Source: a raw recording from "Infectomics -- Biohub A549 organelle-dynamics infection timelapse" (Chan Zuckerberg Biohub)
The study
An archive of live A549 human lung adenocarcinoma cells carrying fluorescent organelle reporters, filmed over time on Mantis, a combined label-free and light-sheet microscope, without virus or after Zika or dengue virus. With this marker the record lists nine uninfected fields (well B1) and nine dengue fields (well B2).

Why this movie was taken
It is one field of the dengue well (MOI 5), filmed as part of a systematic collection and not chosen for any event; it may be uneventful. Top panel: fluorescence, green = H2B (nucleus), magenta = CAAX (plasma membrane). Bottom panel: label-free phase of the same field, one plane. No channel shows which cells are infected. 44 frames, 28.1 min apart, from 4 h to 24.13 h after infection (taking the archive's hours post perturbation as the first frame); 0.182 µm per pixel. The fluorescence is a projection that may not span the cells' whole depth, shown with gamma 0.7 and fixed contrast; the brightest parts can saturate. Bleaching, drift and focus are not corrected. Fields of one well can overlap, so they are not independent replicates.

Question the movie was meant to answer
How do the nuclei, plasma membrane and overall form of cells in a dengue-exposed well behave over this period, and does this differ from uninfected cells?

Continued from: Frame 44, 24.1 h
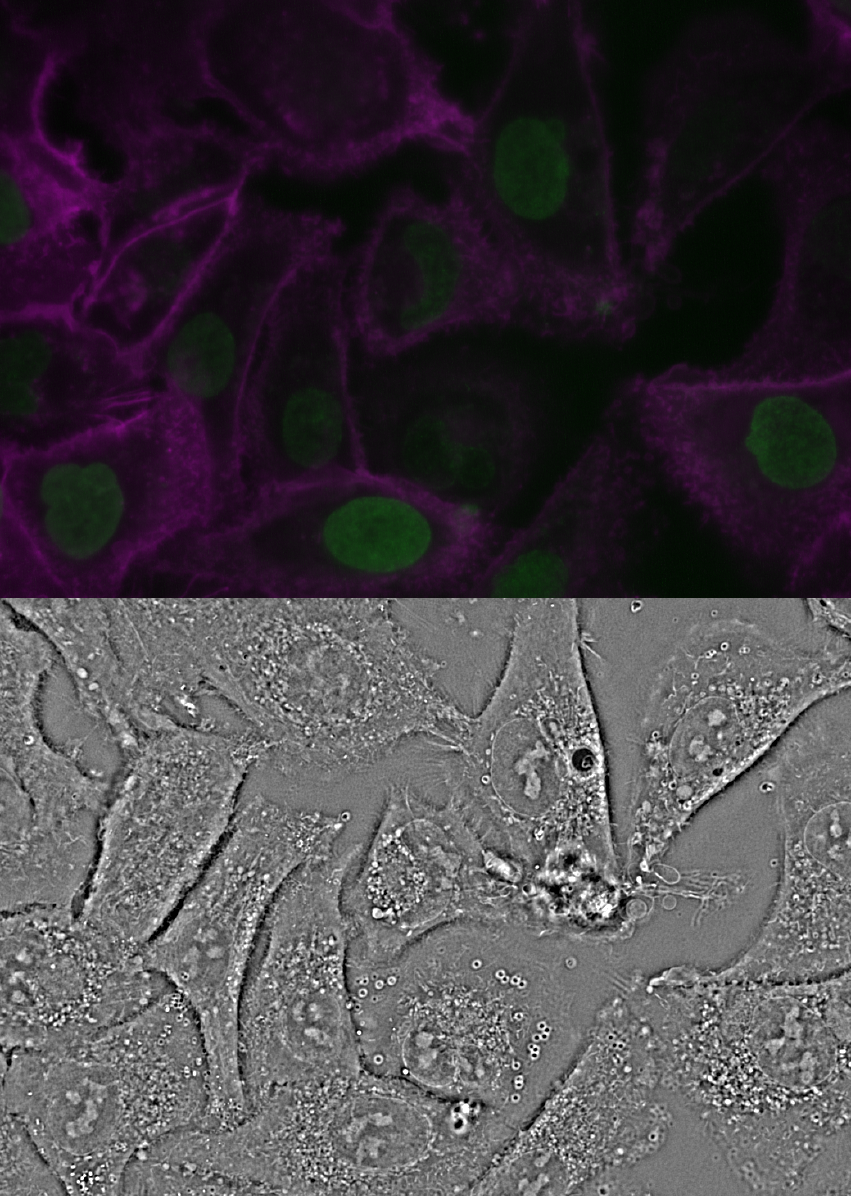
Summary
A549 cells balance adhesion, actin-driven protrusion and actomyosin contraction, so their edges and contacts change while nuclei deform with the cell body. From 4 h, one strongly contractile cell blebbed for hours. It also lengthened, thinned and regained contacts, reversed direction (7.3–8.2 h), then migrated away (9.6–12.0 h) with a whole, uncondensed nucleus, so its blebbing was not apoptotic execution. Neighbours opened and resealed gaps across membrane threads.

Division continued. A left-hand cell probably divided at 8.7–9.1 h. The lower cell and the elongated cell divided around 14.3–15.2 h, and both pairs of daughters decondensed their chromatin and spread. Another left-hand cell divided at 18.5–19.0 h, and one at the field's edge probably did at 21.8–22.7 h. One daughter of the elongated cell collapsed by 20.4 h, broke its chromatin into separate spheres (20.9–21.8 h) and was disintegrating by 24.1 h, most probably after apoptosis. Most other cells stayed attached, with interphase nuclei.

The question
Partly for behaviour; hardly for the comparison. In this dengue-exposed field, nuclei mostly stayed whole and mobile, membranes kept remodelling, and cells divided (14.3–15.2 h and 18.5–19.0 h show this best). One death (20.4–24.1 h) and one persistent blebber (4.0–12.0 h) were exceptions. Blebbing was already present in the first frame, so its onset cannot be timed to infection. Four uninfected B1 fields from the same hours also contain mitoses and strongly blebbing cells; one cell rounded and blebbed at 4 h had re-spread by 6.8 h. No comparable collapse was recognised there in frames about 1.4 h apart, whereas a second dengue field showed one by 16.6 h. With one well per condition, fields that may overlap and so few deaths, that is no evidence of an effect. No marker identifies infected cells, so normal behaviour could reflect uninfected cells or tolerated infection. Infection staining, later times and replicate wells are needed.

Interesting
1. Granules become denser with time, and curved or lobed nuclei lie against them, but this is not specific to dengue. The share of cell area occupied by bright granule-scale texture in phase rises about 1.3-fold here (4.0–5.4 h to 22.7–24.1 h) and 1.4- to 1.8-fold in the four uninfected fields. The measure also counts blebs and edges. Culture ageing or light exposure could drive it. Confidence is high that the rise occurs without virus, low for its cause. Stain LipidTOX and LAMP1, and vary the light dose.

2. One nuclear bud becomes a separate round body of about 4 µm by 6.8–7.7 h and is still beside the nucleus at 24.1 h, probably a micronucleus, while the other bud shrinks to a bump. Relative to the nucleus, its H2B signal falls from about 0.8 to 0.3–0.5 between 6.8 and 18–20 h and it looks ring-like, so it may swell or lose chromatin; depth could contribute. Confidence is moderate for persistence, low for the loss. Full-depth imaging with lamin and cGAS reporters would test this.

3. One sister dies about 5 h after cytokinesis while the other survives after hours of blebbing. A midbody-like bulge lay between them from 16.2 to 19.9 h; in one study, control cells cut the bridge about 55 min after it formed (PMC10390626), although midbody remnants can outlast the cut. Delayed abscission, faulty segregation, unequal viral load or phototoxicity could explain the death. Confidence is high for collapse, fairly high for apoptosis given the chromatin spheres, low for cause. Use reporters for caspase-3, dengue and tubulin, with reduced light, across many sister pairs and uninfected controls.

